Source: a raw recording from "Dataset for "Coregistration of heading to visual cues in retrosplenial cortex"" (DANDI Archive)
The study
The authors image calcium activity in posterior dysgranular retrosplenial cortex of awake, head-fixed mice inside a round, air-floated chamber with visual cues on its wall, in local excitatory neurons or in incoming axons. They ask how this cortex aligns the sense of heading with visual landmarks.

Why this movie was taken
It is one of many recordings and was not chosen for what it shows. A motor turns the chamber (wall and floor) around female mouse SKKS089, with the second of two sets of wall cues, swapped between recordings. Excitatory neurons express GCaMP6s (Slc17a7-Cre; brighter when calcium rises with firing). One two-photon fluorescence panel, 1.63 µm per pixel. The 150 frames span 0 to 59.6 s, about 0.4 s apart, each an average of 4 raw frames (timed at 10 frames/s as in the paper; the file states about 20). The excerpt is from the first rotation block. Heading starts at 118 degrees and changes by about 21 degrees per second; full turns end at 17.4, 34.5 and 51.8 s. Cue positions are not recorded. Sideways motion is corrected, focus shifts and bleaching are not; contrast is fixed, smoothing is light, and the view may be rotated or mirrored.

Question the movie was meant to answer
Does the activity of individual retrosplenial neurons vary with heading relative to the chamber as it turns, and is any such relation repeated across turns?

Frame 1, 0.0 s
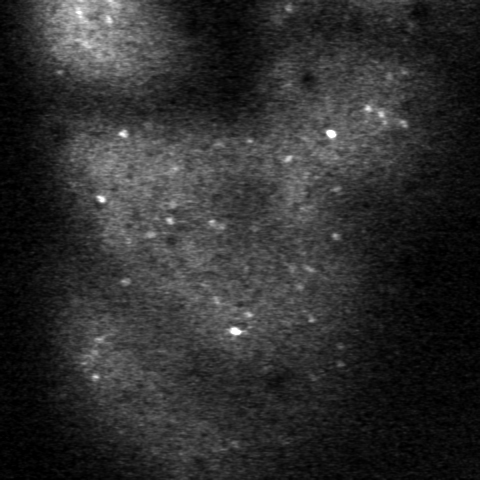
This is a patch of dysgranular retrosplenial cortex in an awake mouse, where excitatory neurons combine visual landmark input with head-direction signals that reach the region largely by way of the anterior thalamus. Spikes open voltage-gated calcium channels, and GCaMP6s binds the incoming calcium and brightens. It rises over a few hundred milliseconds and decays over a second or more, so at about 21 degrees per second a brief burst would smear across tens of degrees of heading. In earlier work, some retrosplenial cells fired over a restricted range of headings. Here the motor turns the wall and floor around a fixed head, so the cues sweep past with little of the vestibular input that normally accompanies a turn, and a heading-tuned cell should brighten once per turn at the same angle.

At 118 degrees, activity looks sparse: a few compact, probably somatic spots are very bright, about a dozen are dimmer, and most neurons merge into a diffuse haze of dendrites and axons. The broad dark bands are probably shadows of surface vessels, so they need not mean silent tissue. One frame cannot separate a firing cell from one that is steadily bright through high expression or calcium overload; only changes that recur across turns can.

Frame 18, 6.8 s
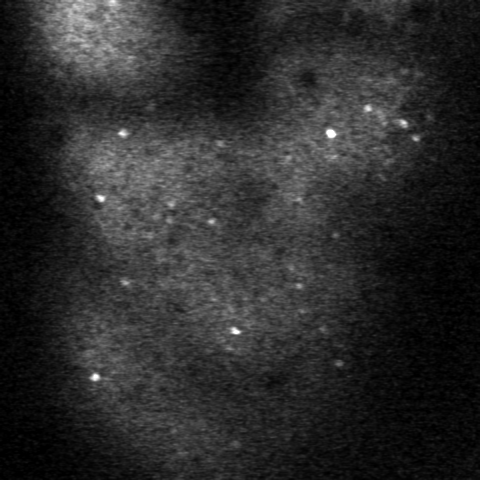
Individual excitatory neurons are switching in and out of activity at different times, while the surrounding neuropil haze stays about the same, so this is not one wave of excitation or arousal. During about 140 degrees of chamber turn, one cell left of the patch centre brightens around 3.2 to 4.4 s and fades by 5.6 s. Its close neighbour, dim at 3.2 s, brightens at 4.4 to 5.6 s and is faint again by 6.8 s. A cell near the lower left edge rises by about 3 s and stays bright, and another near the right-hand cluster emerges only at 5.6 to 6.8 s.

Neighbours out of step are hard to explain by a focus shift, so spike-driven calcium is the likelier cause. This could be heading tuning, but spontaneous firing or a single cue would look the same before a heading repeats. The brightest cells vary little, favouring high baseline calcium or expression, or sustained firing, over narrow tuning.

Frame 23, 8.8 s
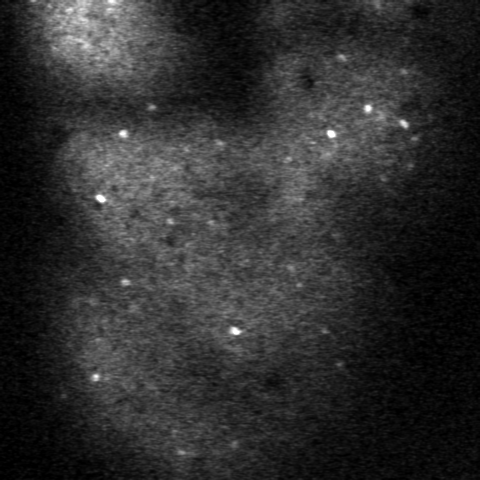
The set of active neurons is turning over as the chamber moves another 42 degrees or so, with some cells gaining calcium while others lose it. One cell at the edge of the dark band above the left-hand patch and another above the right-hand cluster are barely visible at 6.8 s and emerge between about 7.6 and 8.8 s. A third, near the bottom, appears by 7.2 s and persists. Within the right-hand cluster, one cell brightens by 8.8 s while the outermost dims. A cell near the patch centre fades mostly by 8.0 s, and the lower-left cell that had stayed bright also weakens.

The fading cells have probably fired less or stopped, leaving GCaMP6s to unload its calcium, so their firing ended before their signal did. Different cells preferring different headings would produce this staggered handover, but so would sparse spontaneous firing. The first turn is only about half complete, so no heading has yet repeated to separate the two.

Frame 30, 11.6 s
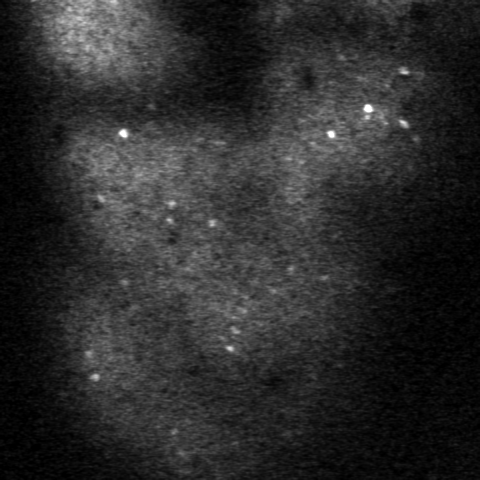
Two of the brightest neurons lose most of their calcium signal at different times during about 58 degrees of turning. The lower-central cell stays bright through 9.6 s and is much dimmer by 10.4 s. The left-edge cell holds until 10.8 s, then fades by 11.6 s. Falls over roughly a second fit GCaMP6s unloading calcium after firing slows or stops. They also correct my earlier reading: these two are not simply locked bright by expression or calcium overload. The brightest right-hand cell is not constant either: it stays bright but is clearly weaker than in the first 7 s, while the cell at the top of the left-hand patch holds.

Other neurons take over. One near the left-hand patch's centre rises at 9.2 s and stays visible, as does a cell just below the fading lower-central one, which keeps strengthening through 11.6 s. Three more emerge by about 10.8 to 11.2 s: one at the upper right, one at the lower left and one in the left-hand patch. The neuropil barely changes, so population-wide arousal is unlikely. Heading tuning remains possible, but only two-thirds of the first turn is done.

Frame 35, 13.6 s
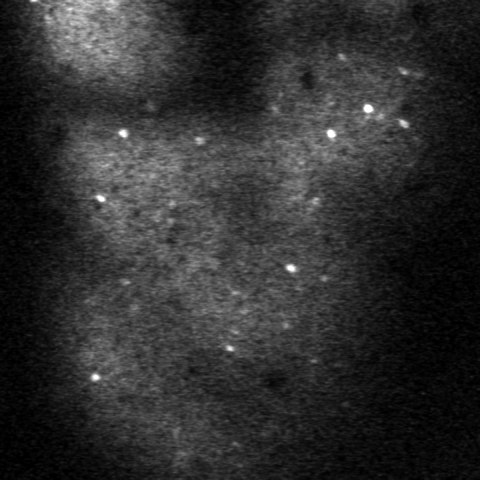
A new set of neurons takes over during about 41 degrees of turning. The cell right of the patch centre is faint at 11.6 s, starts to rise at 12.0 s and is among the brightest from 12.4 s onward. That fast onset suggests a burst, and the later plateau could be continued firing or GCaMP6s slowly releasing calcium. Meanwhile, three cells in and beside the left-hand patch fade together by about 12.8 s, probably having fired less.

The left-edge cell, which had just dimmed, begins to recover by 12.4 s and is bright again by 12.8 s. Losing and regaining calcium within about 2 s, with no repeat of heading, fits intermittent firing or a broad, uneven response better than one narrow heading field. The brightest right-hand cell also dips, lowest near 12.0 s, and partly recovers. The lower-left cell strengthens, and another above the patch centre emerges only at 13.6 s. The neuropil barely changes while cells move in opposite directions, arguing against a shared arousal or focus effect. The first turn is about four-fifths complete, so tuning is still untested.

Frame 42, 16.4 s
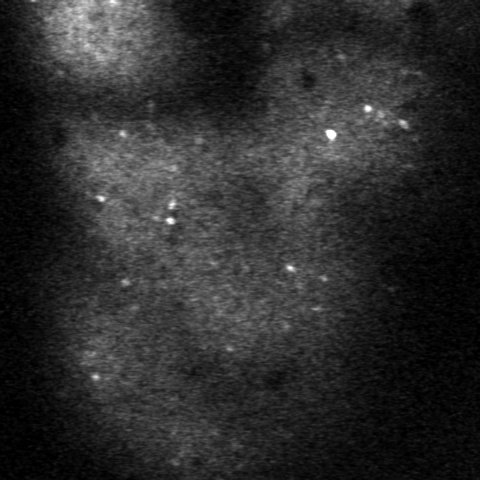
Three neighbouring sources in the left-hand patch fire nearly together, two rising from 14.8 s and the weakest by 15.2 s. The weakest fades by 16.0 s and the upper one dims by 16.4 s, while the lowest lasts longer. Such a fast rise and slower, unequal fall fits a brief shared burst, with GCaMP6s then unloading. Two of the three have fired before: the upper is the cell that brightened around 3.2 to 4.4 s, and the lowest is the close neighbour that followed at 4.4 to 5.6 s. They fired in sequence then, at headings more than 100 degrees from this one, so they are probably separate cells, and a single narrow heading field fits neither. If heading drives the joint burst, it should return near 32 s.

Meanwhile, several established neurons lose calcium over about 58 degrees of turning, including the left-edge, lower-left and lower-central cells and the one right of the patch centre. The cell at the top of the left-hand patch dims by 15.6 s and one right-hand cell weakens by 16.4 s. The brightest right-hand cell gains from 15.6 s, arguing against uniform dimming, though a slight focus shift could contribute. The first turn is nearly done, without a repeat yet.

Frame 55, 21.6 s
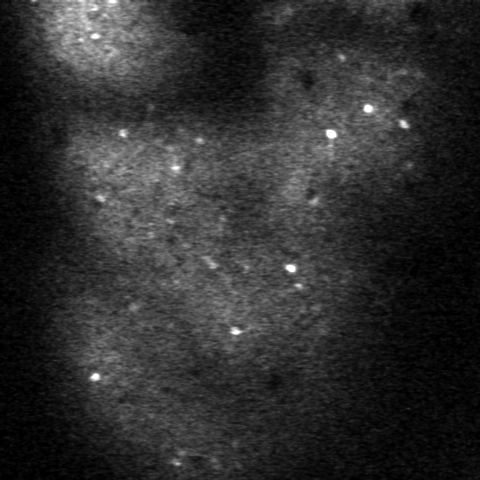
The first turn closes at 17.4 s, so headings now repeat, and the first comparison is mixed. The clearest match is a small cell just below the neuron right of the patch centre: it gains calcium from about 20.4 s, and it was also active at about 4 to 7 s, equivalent to 21.3 to 24.3 s now. The lower-left neuron also regains calcium from about 20.4 s, just where it rose in the first turn (about 3 s), but it strengthened around 13.6 s too, at a very different heading. The neuron right of the patch centre brightens strongly by 18.8 s, roughly 140 degrees from its first-turn onset at 12 s, which argues against a single narrow heading field.

The three-source burst has largely decayed by about 18 to 19 s, as expected once firing stops and GCaMP6s unloads. Others take over: a cell at the lower edge climbs from about 17 s and stays bright, one in the left-hand patch builds up by 19.2 s, one in the top-left tissue appears by 18.8 s, and the upper lower-central one returns by 20.8 s. Meanwhile the left-edge cell dims and the neuropil stays about the same, so this remains cell-specific firing rather than shared arousal.

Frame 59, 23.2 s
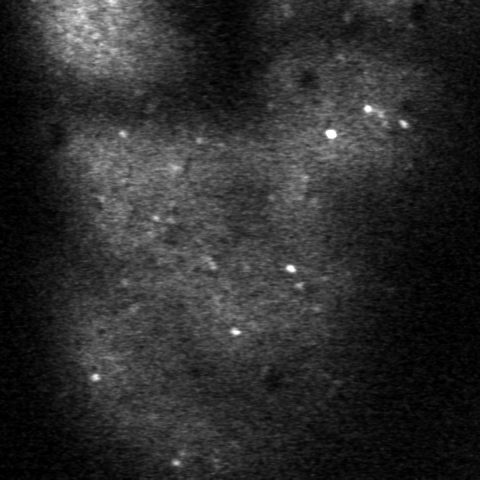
More neurons lose calcium than gain it over about 33 degrees of turning. The left-hand patch cell that built up by 19.2 s is much weaker by 23.2 s, and another at that patch's left edge is faint from 22.8 s. The top-left cells drop together by 22.4 s, with one returning briefly at 22.8 s, so a slight focus shift may contribute there. Against a purely optical cause, the weakest of the three sources that burst together near 15 s brightens at 22.4 s and persists, now without its two partners, so at least this one can fire independently. A faint source, possibly a pair, also emerges between the two outer right-hand cells by 22.4 s, while the brightest cell of that cluster holds steady.

The small cell below the neuron right of the patch centre is still active, as it was at matching headings in the first turn. The lower-left neuron dims from about 22.8 s, whereas its first-turn fall near 7.2 s would repeat only near 24.6 s. Its rise repeated more closely than its end, roughly 40 degrees early, so a broad preference with variable firing remains possible.

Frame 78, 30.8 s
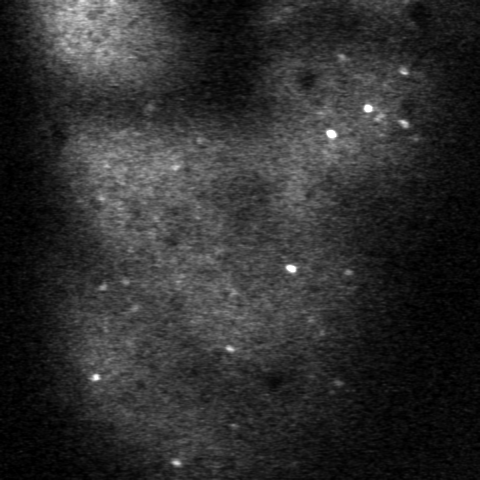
Two candidates for a heading-related repeat appear here. The upper inner cell of the right-hand cluster weakens at 24.8 to 25.6 s and is suddenly bright again at 26.0 s, while its bright neighbour changes little. In the first turn it was dim at 6.4 to 8.4 s and brightened abruptly at 8.8 s, so both rises fall near 300 degrees. It was also dim at 0 to 2.4 s, however, at another heading.

The lower-central neuron dims by 24.4 s and is faint by 25.6 s. A cell just below it emerges by 27.2 s, dips at 28.4 s and is clearer again from 29.6 s. This loosely repeats the first-turn handover, when the lower cell strengthened from about 10.4 to 15 s, equivalent to 27.8 to 32.4 s now. The upper cell fades about 3 s earlier than a strict repeat would predict, and two turns could match by chance.

The bright neuron right of the patch centre looks less tied to heading: it holds its calcium throughout, although it was faint at the matching point of the first turn, around 11.6 s. Fainter cells join late, including one at the upper right by 30.0 s. The three-source burst has yet to face its test near 32 s.

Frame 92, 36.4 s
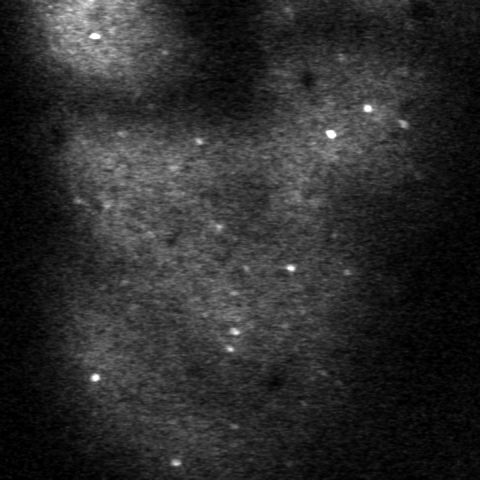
The three-source burst does not return as a group near 32 s. Its upper source flickers up at 32.4 s to about half its former brightness, the weakest barely rises and the lowest stays dark. The brightest left-hand patch source at 31.6 to 32.8 s is a different cell, the one that built up near 19.2 s. This is weak evidence for heading tuning.

A top-left neuron fires strongly from 31.6 s, probably in a burst, since it is absent one frame earlier. It is the cell that came on at 18.8 s, so it returns roughly 95 degrees early. Apart from a one-frame dip at 34.4 s it stays bright as the second turn closes at 34.5 s.

The lower-central pair hands activity back. The upper neuron emerges from 32.0 s and peaks by 34.4 s as the lower one fades, and both are moderately active by 36.4 s. The upper cell returns almost 6 s, or about 120 degrees, before its second-turn appearance would repeat near 37.7 s, which weakens this pair as a heading candidate. An upper-right cell meanwhile loses calcium.

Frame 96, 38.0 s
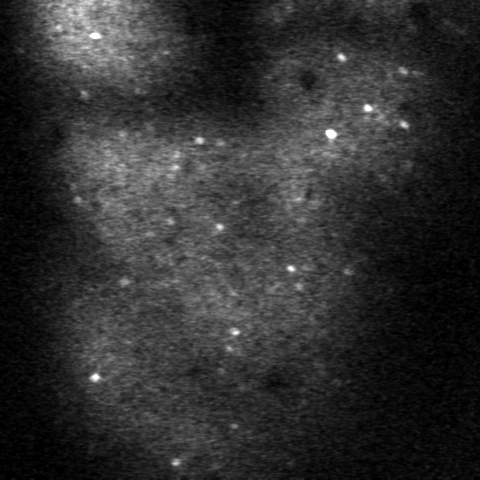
More neurons gain calcium than lose it during about 33 degrees of turning. One upper-right neuron climbs from faint at 36.4 s to bright by 38.0 s, and the cell near the patch centre strengthens over the last second, both probably through renewed firing. Several weaker sources then stand out almost together at 38.0 s, at the far upper right, beside the dark band under the top-left tissue, and in and below the left-hand patch. The fine background of the tissue is unchanged in that frame and a few faint sources fade, so a shared input or a change in behavioural state is a likelier cause than a focus shift.

The heading comparison stays mixed. The top-left neuron is still bright across 36 to 38 s, matching its activity from 18.8 s in the second turn, so its active ranges overlap despite the early onset. The upper lower-central cell is also active at its matching heading as its lower neighbour fades. The lower-left cell has been bright since about 33.6 s and so shows no fresh rise near 37.7 s, where it rose in both earlier turns, which weakens that candidate's repeat.

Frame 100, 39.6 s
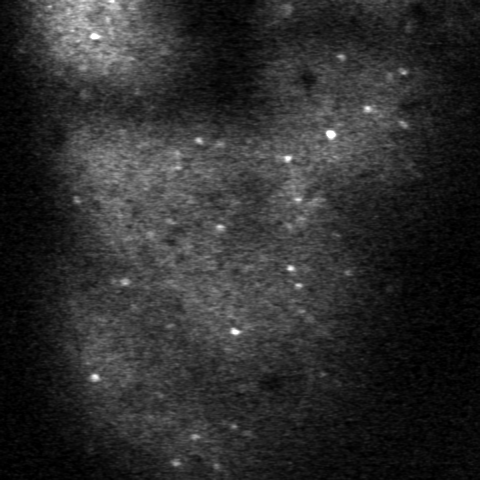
The small cell below the neuron right of the patch centre now fires at the same heading for a third turn, making it the best heading candidate so far. It rises from 38.0 s and peaks by 38.8 s; in the earlier turns it came on at about 4.0 and 20.4 s, so all three onsets fall within about 20 degrees, near 190 to 200 degrees. One such match among many cells could still be chance.

A cell just below the right-hand cluster is nearly absent at 38.4 s and bright by 39.6 s, probably a fresh burst, and one beneath it has been visible from 37.6 s. Both were also active near 4 to 4.4 s, at almost the same heading, but not at the second-turn match near 21.5 s. An upper-right neuron bright at 38.0 s fades steadily, as expected if its firing has slowed and GCaMP6s is unloading. The weak sources that appeared together at 38.0 s now diverge, so focus alone cannot explain them.

The upper lower-central cell brightens by 39.2 s as its lower neighbour disappears. It was also active near this heading in both earlier turns, but its activity at 34.4 s still argues against a narrow field.

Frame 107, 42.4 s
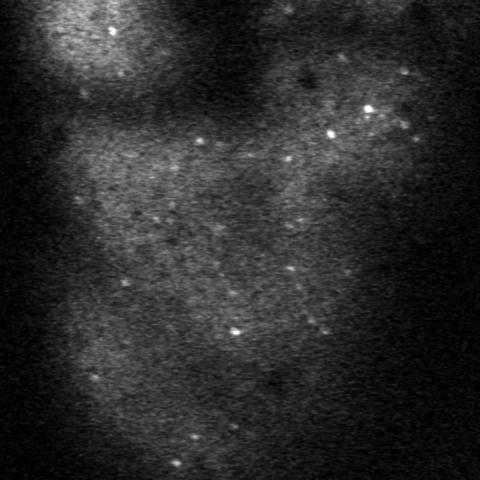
The three left-hand patch sources that burst together near 15 s brighten together again here, at 40.8 to 41.6 s, more weakly than before. The chamber is about 180 degrees from the heading of the first joint burst, so their coactivity recurs but is not locked to heading, which favours a shared input that comes and goes.

Neighbouring top-left neurons hand activity over. The cell that came on at 31.6 s holds through 40.8 s, then fades, while a second appears at 41.6 s and is bright by 42.0 s. Its decline comes roughly 30 degrees later than last turn's.

The upper inner right-hand cell is dim from about 39.2 to 42.0 s and suddenly bright at 42.4 s. Abrupt rises at 8.8 and 26.0 s came at headings only about 20 degrees away, so this is a second candidate for a repeat. The lower-left cell loses calcium by 41.6 s, near the match to its fall at 7.2 s. In contrast, the upper lower-central cell stays bright past its previous dimming point. A slight tissue shift from 41.6 to 42.8 s may affect weak sources, but the joint burst began before it.

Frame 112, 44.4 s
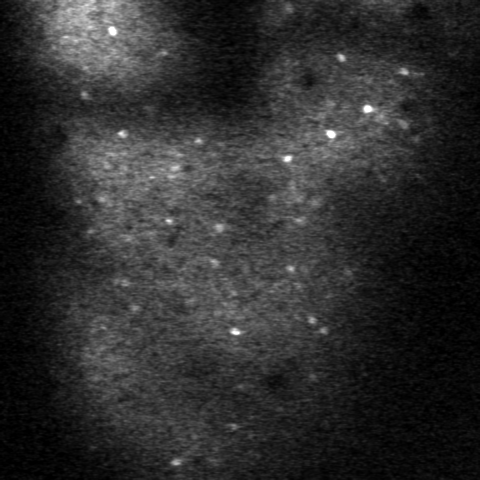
Several neurons begin firing over about 41 degrees of turning while others go quiet, so the active set again turns over cell by cell. At the top of the left-hand patch, the neuron that was bright through most of the first turn regains calcium, faint at 43.6 s and bright by 44.0 s. It dimmed rather than rose at the matching heading near 7.6 s, so heading is an unlikely driver. Above the right-hand cluster, another neuron is faint at 42.4 s and bright by 43.6 s. It emerged at 7.6 to 8.8 s in the first turn, equivalent to 42.1 to 43.3 s now, making it a new tuning candidate, but it did not rise at the second-turn match near 25 to 26 s.

The cell just below the right-hand cluster, toward the patch, also brightens by 43.6 to 44.0 s. The brightest right-hand cell meanwhile weakens markedly, lowest at 43.6 to 44.0 s, and is recovering by 44.4 s, so even this cell is modulated. The lower-left cell's calcium decays by 43.2 s, probably after reduced firing, and the cell above the patch centre only blinks off at 43.6 s. The upper lower-central cell stays bright. These opposite changes make a focus shift an unlikely sole cause.

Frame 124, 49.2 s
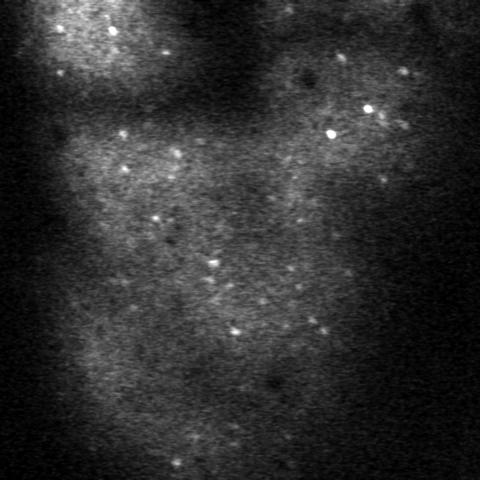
Activity keeps passing from cell to cell over about 100 degrees of turning, but the lower-central handover fails its third test. The lower cell should have returned near 45.7 s; it does not emerge, and the upper one only dims around 46 to 47 s before recovering. This further weakens the pair as a heading candidate.

Elsewhere, a neuron in the top-left tissue fires from 45.6 s and stays active, while the cell near the patch centre fades by 48.4 s and the one below it builds up. The neuron just below the right-hand cluster holds through 48.0 s, then loses much of its calcium, probably because firing stopped. The cell at the left-hand patch's upper edge dips near 46 s and rebounds, suggesting repeated bursts.

Two members of the left-hand trio are active again, but apart: the lowest from 44.4 to about 47 s, and the weakest from 47.6 s, brightest at 49.2 s after a one-frame dip. The second matches the heading of the original burst, whose window is just opening, though it began early. A cell below the top-left tissue also comes on abruptly at 48.8 s; it rose at 15.2 s, almost the same heading, but not in the second turn.

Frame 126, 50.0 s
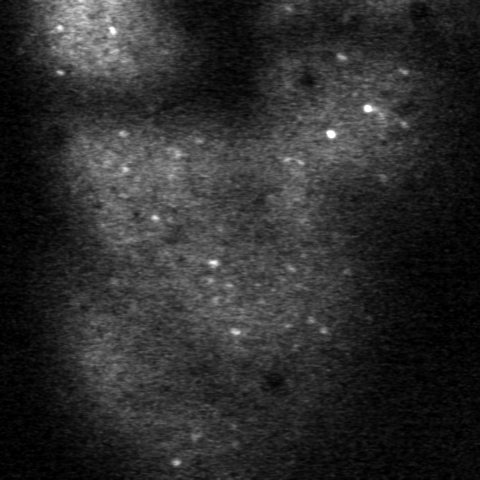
The three-source burst in the left-hand patch repeats only in part at its second heading test. Its weakest member is brightest at 49.2 to 49.6 s, inside the window of about 48.9 to 49.7 s, and is still clear at 50.0 s. The other two stay faint, and the weakest had already come on at 47.6 s and fired at other headings near 22.4 and 41 s. The trio as a group is therefore better explained by occasional shared input than by heading tuning.

Over these 17 degrees or so, several neurons lose signal together, including the two upper left-hand patch cells and some faint central ones. The cell at the lower right of the top-left tissue fades by 49.6 s and is lost by 50.0 s, rather fast for GCaMP6s unloading alone. A thin, curved process, probably a dendrite or axon segment, becomes visible only at 50.0 s just below and inward of the right-hand cluster. A small focus shift could contribute, although local calcium entry could also light the process. The two brightest right-hand cells change little.

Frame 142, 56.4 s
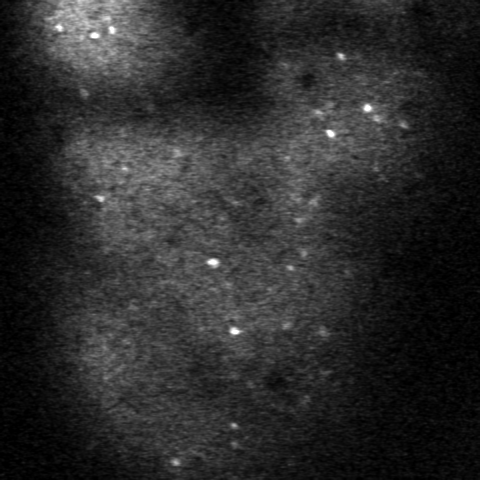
Fresh firing in single neurons marks the start of the fourth turn, which begins at 51.8 s. In the top-left tissue, a third neuron lights up between two already active ones, absent at 52.0 s, bright by 52.4 s and still bright at 56.4 s. It is the cell that came on at 18.8 and 31.6 s, and it returns within about 20 degrees of the first of those onsets. It was silent at this heading in the first turn, so the repeat is incomplete.

In the right-hand cluster, a cell between the upper inner and outer ones fires a sharp burst at 53.6 to 54.0 s and decays over the next 2 to 3 s, as expected for GCaMP6s unloading. At the left edge of the left-hand patch, another neuron is firing by 52.0 s, while the trio's weakest member loses its calcium by 53.2 s. The two brightest central cells strengthen by 52.0 s. The lower-left cell stays silent through the heading where it rose in the first two turns.

Below the right-hand cluster only weak sources appear, and the small cell below the neuron right of the patch centre has not yet come on, though its window near 55 to 58 s is still open. The curved process is still visible at 52.0 s, so momentary focus jitter alone is a less likely explanation.

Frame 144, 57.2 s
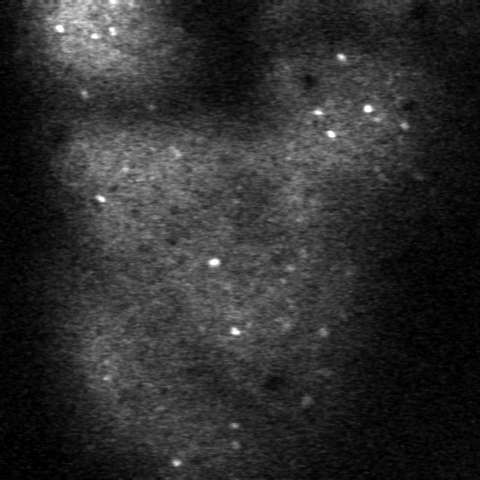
The small cell below the neuron right of the patch centre, the best heading candidate so far, stays dark as the chamber passes the heading where it fired in three earlier turns (matching about 55.5 to 57.2 s now). Failing now argues against a dependable heading response, though tuned cells need not fire on every pass.

Among the top-left neurons, the middle cell, lit since 52.4 s, begins to dim at 57.2 s while its left neighbour strengthens. Its decline falls near the matching point of its second-turn fall (about 56.8 s), modestly supporting this candidate. The burst below the right-hand cluster has now also missed its window of about 56 to 57 s, which weakens heading as its cause.

Inside that cluster, toward the patch, a neuron is faintly visible at 56.4 s and jumps to bright at 57.2 s, probably a fresh burst. It has been quiet at every heading until now, so it has no earlier turn to match. The brightest right-hand cell beside it is at another low, so neighbours again change in opposite directions, and a focus shift could explain only part of this.

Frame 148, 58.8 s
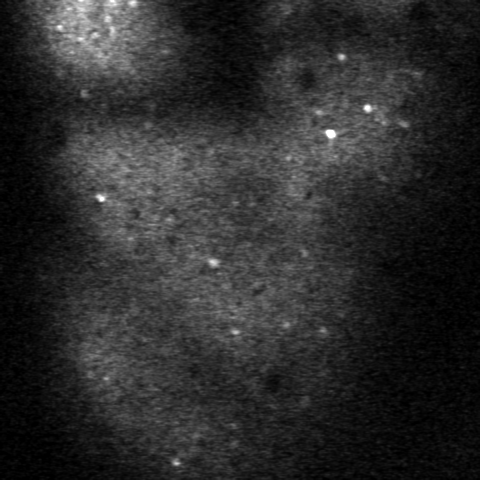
More neurons lose calcium than gain it over about 33 degrees of turning. The two bright central cells dim steadily through 58.8 s, and the faint pair near the bottom weakens by 58.4 s. Gradual decay fits GCaMP6s unloading after firing slows. The inner cell of the right-hand cluster that burst at 57.2 s dims to roughly half by 58.8 s. Its lower neighbour, the brightest right-hand cell, recovers from its low from 58.0 s, probably through renewed firing, while the cell at the left-hand patch's edge stays bright, so the loss is not uniform.

The top-left group weakens together by 58.0 s, including the left cell that had just strengthened. Small spots then appear beside it, so a focus shift may contribute, and the middle cell's decline is weaker evidence for a heading-locked offset than I suggested.

The fourth turn is less than half complete. So far, individual activity clearly varies, but no neuron shows a dependable response at one heading in every turn: the small cell below the neuron right of the patch centre managed three turns and missed this one.

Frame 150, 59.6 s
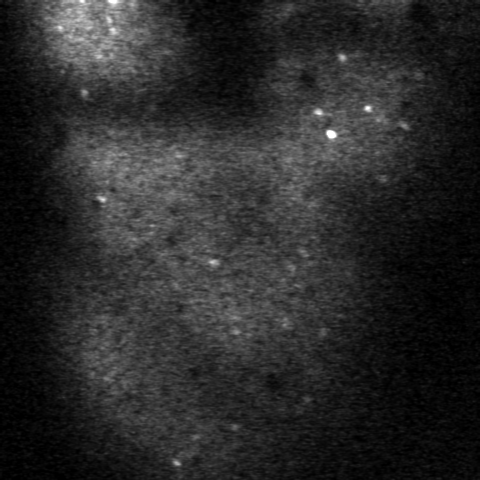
One neuron starts firing again while others quieten, over about 17 degrees of turning. The inner cell of the right-hand cluster, toward the patch, strengthens by 59.2 s and is bright by 59.6 s, about 2 s after its burst at 57.2 s. It had no clear burst in the first three turns, so heading alone cannot explain it. The brightest cell beside it changes little, so a fresh burst is likelier than a focus shift.

The upper inner cell of that cluster dims through 59.6 s, much as it did before its abrupt rises at 8.8, 26.0 and 42.4 s. The fourth rise, due about now, is not reached. The left-hand patch's edge cell and the upper central cell also dim, fitting GCaMP6s unloading, though mild focus drift could contribute.

Across nearly three and a half turns, activity clearly varies cell by cell. Two cells repeat suggestively, this one and the small cell below the neuron right of the patch centre, but the second failed in the fourth turn. Weak or broad tuning would need traces averaged over many more turns.

